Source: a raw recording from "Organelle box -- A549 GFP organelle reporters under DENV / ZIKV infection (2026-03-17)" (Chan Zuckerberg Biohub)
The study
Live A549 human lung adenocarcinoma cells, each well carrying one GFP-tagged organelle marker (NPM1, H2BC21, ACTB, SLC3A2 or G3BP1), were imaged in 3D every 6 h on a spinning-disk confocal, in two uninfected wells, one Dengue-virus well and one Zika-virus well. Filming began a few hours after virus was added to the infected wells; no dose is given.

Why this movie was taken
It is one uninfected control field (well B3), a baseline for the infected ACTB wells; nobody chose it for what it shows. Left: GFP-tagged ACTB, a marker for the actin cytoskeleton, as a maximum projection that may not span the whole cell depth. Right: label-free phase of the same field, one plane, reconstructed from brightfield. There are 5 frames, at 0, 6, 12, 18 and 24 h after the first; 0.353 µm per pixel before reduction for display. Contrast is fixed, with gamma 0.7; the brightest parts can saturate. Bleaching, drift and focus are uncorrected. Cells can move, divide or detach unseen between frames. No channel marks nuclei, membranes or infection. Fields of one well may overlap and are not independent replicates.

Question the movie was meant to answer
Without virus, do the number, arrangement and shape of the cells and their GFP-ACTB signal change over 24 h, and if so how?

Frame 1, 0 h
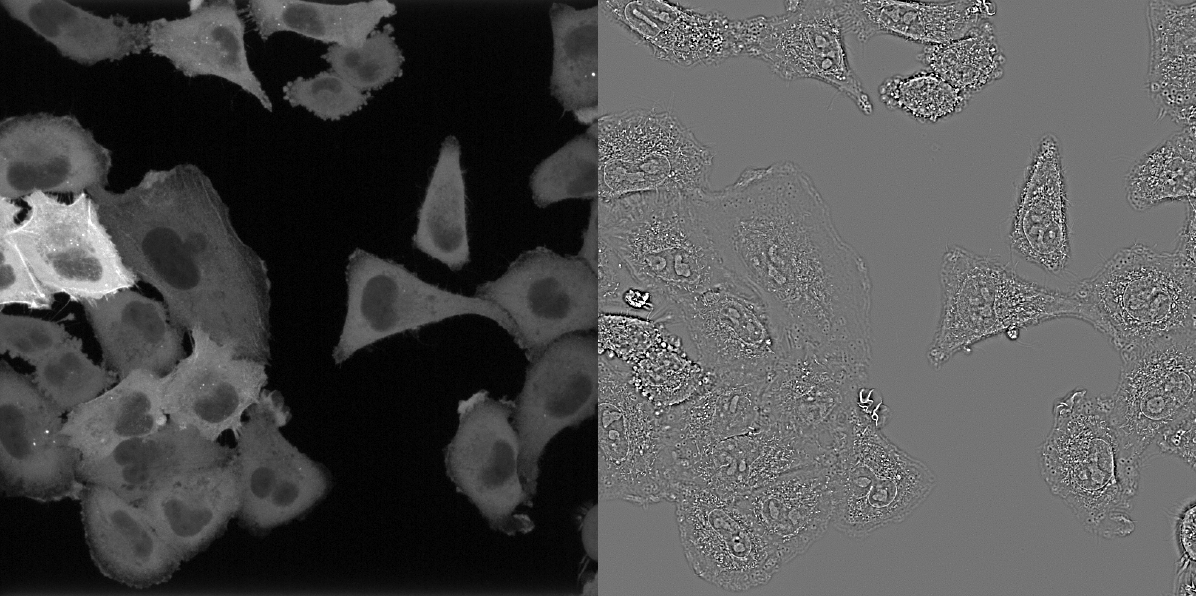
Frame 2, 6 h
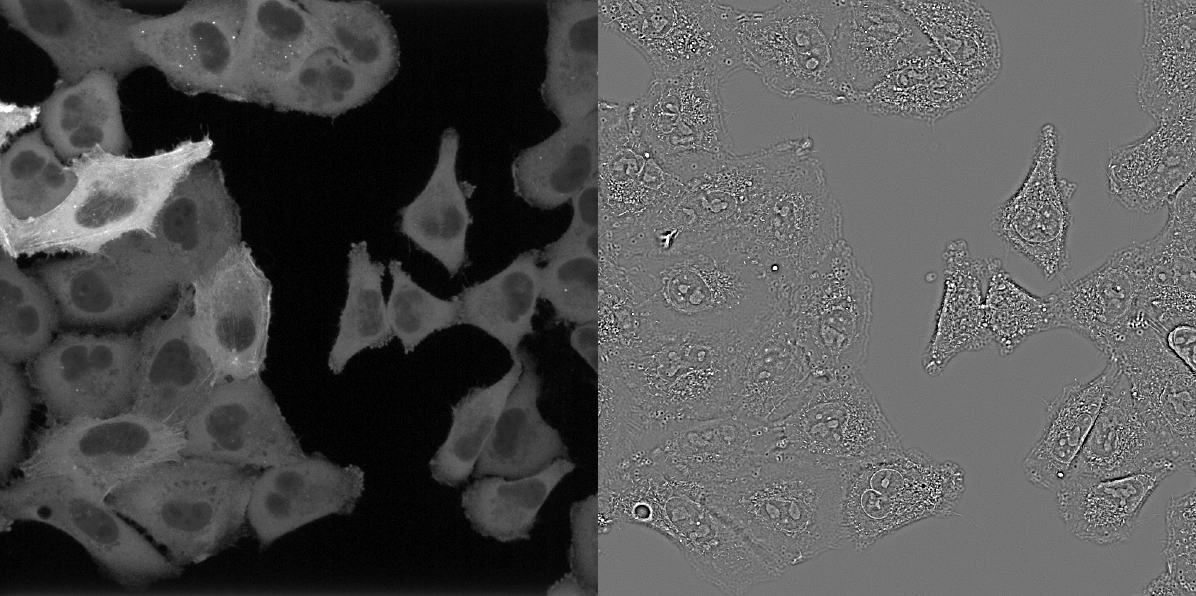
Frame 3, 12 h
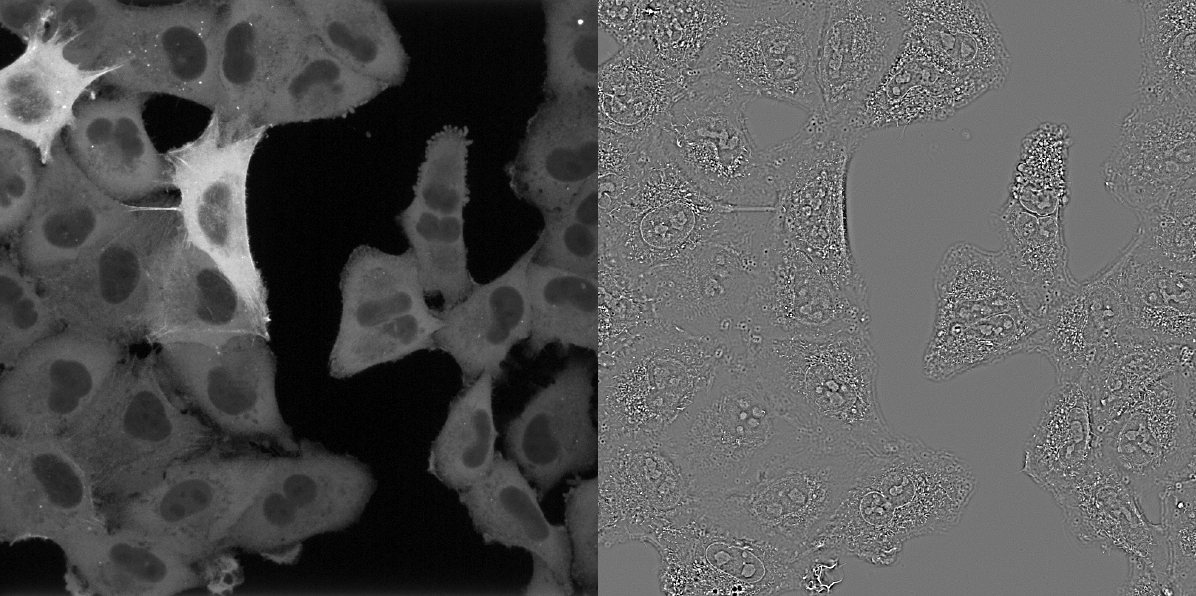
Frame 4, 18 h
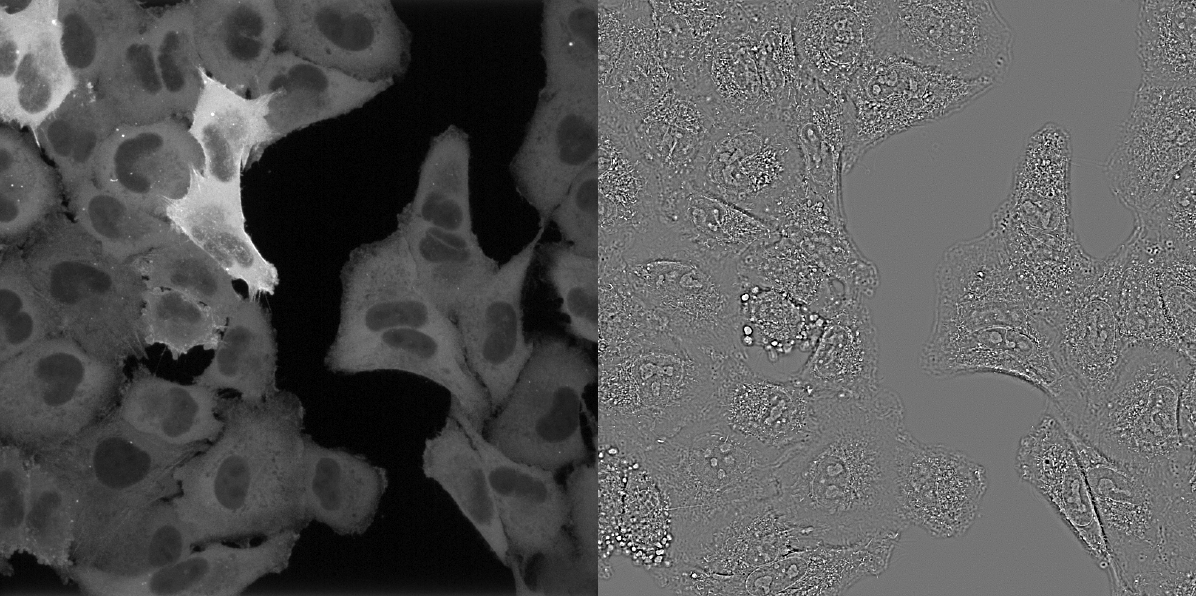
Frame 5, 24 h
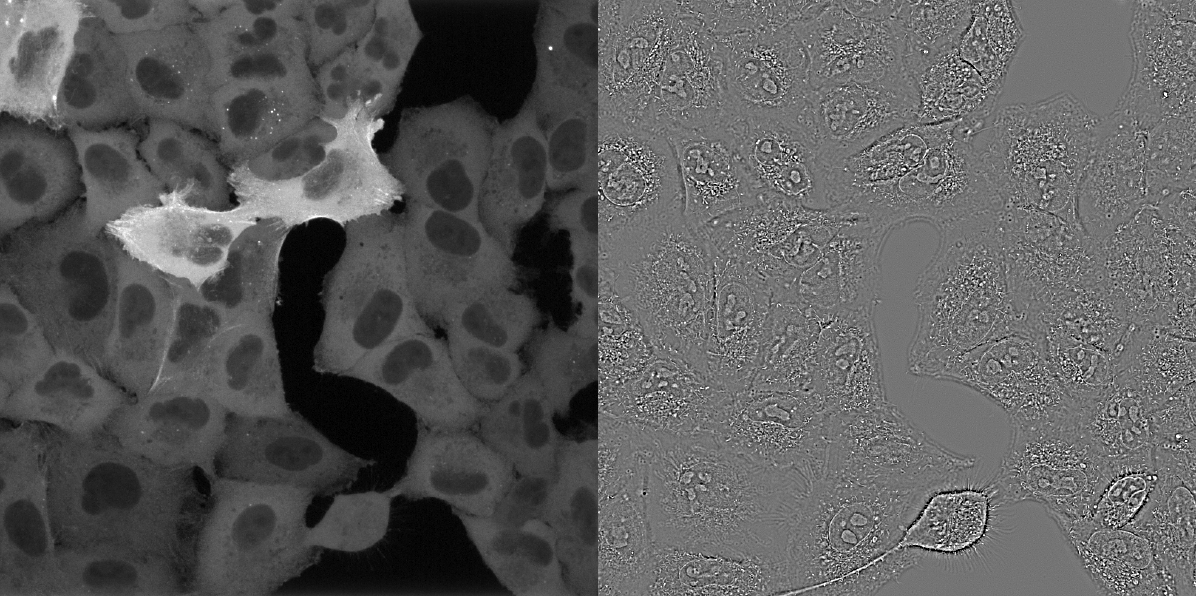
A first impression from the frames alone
Two anchor points of a cell group hold their place for 18 to 24 h while the cells that own them divide. Seen: the triangular cell's island-facing lower corner is at nearly the same place at 0, 6, 12, 18 and 24 h, although the cell there becomes a probable daughter, then part of a broad two-nucleus body, then a flat cell. The tapered cell's tip also holds its place from 0 to 18 h through its probable division. Meanwhile the rest of the group spreads and the opposite island remodels. Known: mitotic cells can leave adhesions and retraction fibres that guide respreading of daughters into the parent footprint. Inference: a substrate or matrix mark, or a long-lived adhesion passed to a daughter, may pin these points. This could help explain why the channel of bare substrate remains at 24 h, because one bank barely advances where it is pinned. The earlier notes mention footprint refilling at single intervals but not this persistence.

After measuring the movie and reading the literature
Two cell corners persist across apparent divisions
In one field of uninfected lung-cancer cells, two pointed cell ends stayed within about 20 pixels of the same places for 18 hours while each owner apparently divided once, probably because daughters spread back into the mother's outline, though the cause was not tested and the edge between corners was just as still.

Two pointed ends of a small cell group were said to hold their places for 18-24 h while their owners divided. Two limits come first. The claim depends on tolerance: both points pass at 20 px and neither at 15 px. And no immobile debris allowed true registration.

Within those limits, 2 of 2 named points persist from 0 to 18 h. The triangular cell's corner stays 11-16 px from its start and is about 24 px nearer the island side by 24 h; the tapered tip stays within 8-17 px and is overrun by 24 h. Both are visible in projected GFP and in single-plane phase, so projection did not make them. One nucleus becomes two in each case. Division is inferred, once per cell.

Sharp corners lasting 0-18 h are 2 of 11 here and 0 of 45 in four other movies. Shifted maps gave two or more matches in at most 0.35% of trials, but this ignores slow edges and choice by eye.

Several measurements oppose special anchor points. The straight edge between the triangle's corners moved 5.3 px, less than the corner's 9.7 px; the other corner on that side moved 4.6 px. A pointed end in the Zika field lasted 6-24 h within 15 px with no division seen. A tapered tip in well A3 moved about 49 px as its owner apparently divided.

The likely biology is familiar: daughters spread back into the mother's outline along retraction fibres (PMC7614879), and integrin scaffolds left there can be reused (PMC10920918). One apex in well A3 supports this, refilled by two blebbing daughters. I added a footprint test. Cells at the next frame cover 91% and 94% of the two dividing cells' outlines, above the 78% and 83% means for outlines shifted 15 px. But the tapered cell covers 94% of its own outline across an interval without division. Refilling is thus not distinguished from slow edges, and I hold it at about 60%, with slow edges and chance at about 30%. Adhesion and matrix were not imaged, so mechanism is untested.

Pinning does not explain the open channel: the right bank moves with its corner, and the opposite bank was about as still to 18 h.

The record has no paper. What remains new is a small descriptive case in A549. Paxillin or β5 integrin filmed every few minutes would show whether anything stays at the corner through mitosis.

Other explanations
1. Slow edges and chance, picked afterwards, with no role for division (about 30%). For: failure at 15 px; post hoc choice; 29% of edge within 15 px; equal coverage without division (0.94); a tighter corner in other6 without visible division. Against: sharp corners recur together in 0 of 2,000 shifted maps (0.35% with blunter corners), and nearby-still edges elsewhere kept a corner in 0 of 9 cases.

2. Point-specific durable adhesion or matrix mark (about 5%). For: one corner is recognisable at five times; deposited footprints are known (PMC8257581). Against: the edge between corners is stiller; the tip is overrun at 24 h; no adhesion or matrix channel.

3. Drift, projection or threshold artefact (about 5%). Both points are seen in GFP and single-plane phase, so projection does not create them. Unmeasured drift of several pixels could shift distances across the 15-20 px limit.

A generally static bank, not anchored points, is compatible with the best explanation and rival 1.

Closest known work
Nearest: PMC7614879 (opened, passages read). Control MCF10A daughters take up the mother's footprint, attributed to retraction fibres and adhesions that persist in mitosis; HRasV12 reduces it. Same: refilling after division. Differs: another line, followed at mitotic exit; no corner tracked over 18 h in the passages read. What is left as new is only a small descriptive case in A549 at 6 h sampling.

PMC10920918 (opened, passages read): β5-integrin scaffolds anchoring mitotic retraction fibres acquire paxillin as daughters respread. Same: a candidate mechanism. Differs: molecular imaging over minutes to hours in other cells.

PMC8257581 (opened, passages read): MDCK cells leave long-lived footprints with fibronectin and laminin and reverse at their edges. Same: edges slow at new ground. Differs: patterned migration, mainly with division blocked.

PMC10104879, PMC9106588, PMC4949487 (not opened; search abstracts): adhesion in mitosis.

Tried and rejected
Debris registration: no fiducial. Otsu-type masks: the script crashed; replaced by background+18. A 15 px corner criterion: rejects both named points. Automatic nuclear areas: fragmented at 6 h. Footprint coverage as proof of refilling: a non-dividing interval scores equally. Overlap (Jaccard) of whole outlines: confounded by neighbours in the box and not decisive. Pinning as cause of the open channel: not supported.

